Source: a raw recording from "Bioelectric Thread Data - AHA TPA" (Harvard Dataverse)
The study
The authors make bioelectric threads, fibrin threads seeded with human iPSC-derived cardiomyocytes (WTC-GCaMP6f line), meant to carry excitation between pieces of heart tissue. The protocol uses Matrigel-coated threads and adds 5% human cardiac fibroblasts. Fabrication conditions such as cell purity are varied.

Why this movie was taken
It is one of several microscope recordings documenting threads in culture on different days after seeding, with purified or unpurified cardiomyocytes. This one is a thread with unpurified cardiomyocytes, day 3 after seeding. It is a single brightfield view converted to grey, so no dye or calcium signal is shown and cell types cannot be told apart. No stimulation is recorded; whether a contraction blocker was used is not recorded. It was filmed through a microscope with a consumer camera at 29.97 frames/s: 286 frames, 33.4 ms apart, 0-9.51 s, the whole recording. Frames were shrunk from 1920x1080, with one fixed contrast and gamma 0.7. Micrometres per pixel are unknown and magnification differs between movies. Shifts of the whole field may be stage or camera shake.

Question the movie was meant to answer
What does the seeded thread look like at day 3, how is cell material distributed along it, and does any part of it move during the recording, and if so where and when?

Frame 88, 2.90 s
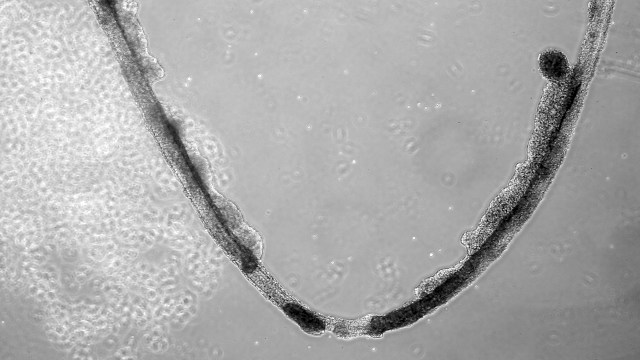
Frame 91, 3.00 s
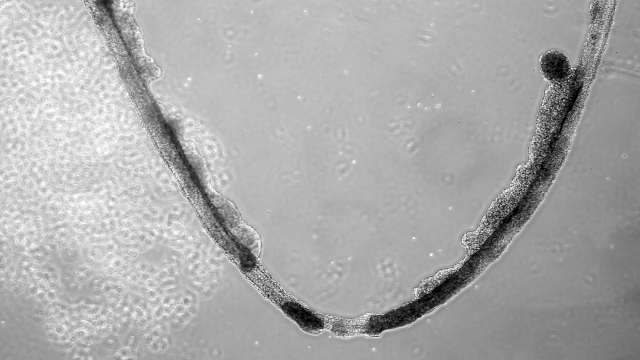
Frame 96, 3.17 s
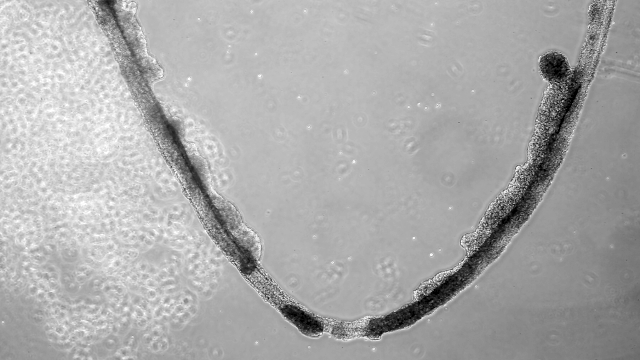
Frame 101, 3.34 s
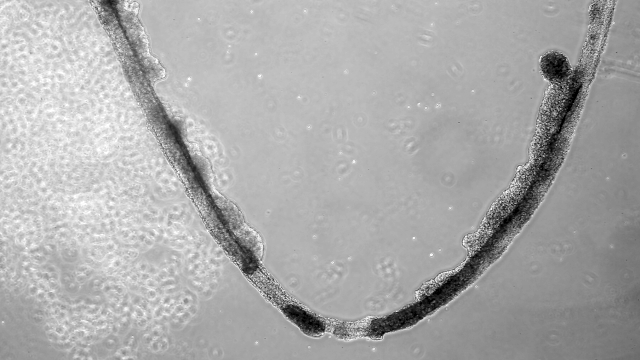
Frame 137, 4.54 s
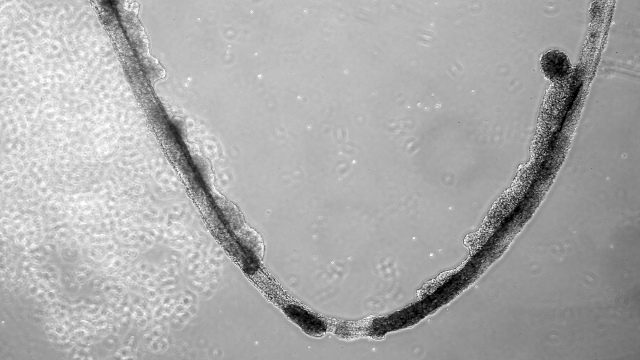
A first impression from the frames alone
The loop opens at each peak, which simple shortening of the visible tissue would not readily produce. Seen: in all three pulls the thinner-coated arm moves outward by about 0.3 thread widths, and most where it exits the view, while the bend lifts. Measured in the earlier summary: the visible path shortens by only about 0.2%. Inference: if this loop simply shortened between fixed ends, it should become shallower and its arms should move inward or straighten. One-sided shortening of the tissue on its inner face should curl it tighter. An arm that moves outward, most at the edge of the view, instead suggests that muscle beyond the view tows it, so the tissue in frame may be largely passive. The brief inward move of the thickly coated arm is the only part that looks like local tightening.

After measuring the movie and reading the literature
Beating heart-cell thread swings open at each pull
In all three complete pulls of one recording, a loop of heart-cell-coated thread opens by about 1.5 degrees, in a way best explained by parts outside the picture moving it, while the visible part also seems to deform in fixed patches from the start, so it may not be just a towed cable.

The cause cannot be tested directly: the anchors, off-screen thread, depth and calcium are not recorded. What is seen is one thread in three complete pulls.

The loop does open, in 3 of 3 pulls. The background is steady to 0.02 px. The thinner-coated left arm swings outward 6.2-6.5 px, about a quarter of a thread width, the bend lifts under 3 px, the span between exits widens 6-7 px and the turning angle falls 1.3-1.55 degrees. The swing is a plateau over the upper arm rather than a sharp maximum at the exit.

Summed visible shortening is about 1 px and cannot directly widen the span by 6-7 px. In a linear rod model, moving the two supports explains 0.95-0.97 of the peak displacement; the left support alone explains 0.74-0.93. Simple contraction in view fits poorly. This supports the first reader on the main motion, with two corrections. Curling the visible part between held ends would bow both arms outward, not inward. And a tow from the left alone is too simple: the thick arm's exit moves inward 2-3 frames before the left exit moves, in 3 of 3 pulls. The model does not exclude contraction in view, because 16 free active patches fit equally well, though they need strains of 3 % or more.

The claim that visible tissue may be largely passive is doubtful but not refuted. The small net length change hides a fixed pattern of shortening and lengthening, about 0.6 % rms, correlated 0.96-0.98 between pulls. It starts 2-3 frames before the left exit moves, but together with the right exit, so it has no clear priority over a pull from that side. A uniform passive rod predicts at most 0.007 % rms and no sign change, and bending explains 3-7 % of the pattern. Against local contraction: no matching thickening, no link to coating density, and strain amplitude follows displacement plus velocity (R2 0.79-0.84), as a drag-limited passive thread might.

Processing could contribute. This is a single-plane projection, shrunk threefold, tracked in small averaged patches; tilt can mimic 0.5-1 % strain. A synthetic inextensible thread was clean in 2 of 3 frames tested, 88 and 90, and failed at 93. The opening itself is far above such errors.

No other movie shows a loop. The record does not mention this and no source paper was found. Contracting cardiomyocytes on fibrin threads are known (PMC6004416), as is uneven strain in engineered tissue (PMC13492994). What remains is a modest caution: whole-thread movement should not be read as local contraction.

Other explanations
(a) Visible tissue wholly passive, its strain following off-view forces. About 35 %. For: displacement plus velocity explains 79-84 % of strain amplitude in time, as a drag-limited tow might; the right exit moves as early as the strain, and reaches half of its peak before the strain does (frames 85.0/176.7/269.5 v 86.6/178.3/270.7). Against: mixed signs and size far above the uniform-rod prediction. A passive rod of uneven stiffness was not modelled.
(b) Out-of-plane tilt or roll giving apparent strain. About 30 % as main source of the strain map (overlaps a). For: local contrast changes by about 19-20 % at the 90th percentile. One view cannot settle it.
(c) Contraction in the visible tissue alone. About 12 %. Simple forms fail, but 16 free patches fit, so it is not excluded. The first reader's premise was wrong: with held ends, uniform curling in view bows both arms outward in the model; it fails because only the left arm swings out.
(d) Tracking bias as the whole source of strain. About 5 %. A synthetic inextensible thread gave 0.07-0.08 % rms at frames 88 and 90 (real 0.58-0.60 %) but failed at frame 93 (1.68 %, max 10.8 %): 2 of 3 frames clean, one pull only. The earlier three-offset version had outliers to 7.5 %. A known -0.5 % contraction was recovered in 8 of 9 blocks; the edge block read -0.02 %.
(e) Stage or camera shake. Under 1 %.

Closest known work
Nearest, PMC6004416 (opened, passages read): human pluripotent stem cell cardiomyocytes on fibrin microthreads beat from day 7; speckle tracking gives average contractile strain 3.56 % (day 7) and 4.47 % (day 21). Same: cardiomyocyte-coated fibrin threads, strain from video. Differs: in the passages read, nothing on whole-thread shape, an opening loop or off-view pulling.
PMC13492994 (opened, passages read): brightfield strain and heterogeneity metrics for hiPSC-cardiac microbundles. Same: uneven deformation in beating tissue. Differs: microbundles on pillars, not a curved thread.
Not opened: PMC10965069 (abstract), subdomain deformation tool; PMC8828044 (abstract opening), asymmetrically paced engineered heart tissue; PMC6030325 (abstract), rod mechanics of soft filaments.
Left as new: only the shape change of this one curved thread and the mixed-sign strain map on it.

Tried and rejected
Stage shake. Uniform visible shortening, curling, unbending and three focal unbending variants. Pull along the left arm's own axis: correlation 0.72-0.75, against 0.88-0.95 for a sideways shift. Bending about an off-centre axis as the cause of the strain: 3-7 % of variance. Coating darkness or its gradient as predictor of strain: r 0.1 and 0.03. Transverse thickening: no correlation. Single-focus timing: too noisy. Three-offset synthetic control: outliers. Other movies' strain maps: unreliable. Not runnable here: full thread with anchors, side view or focus stack, calcium in the same field, contraction blocker.

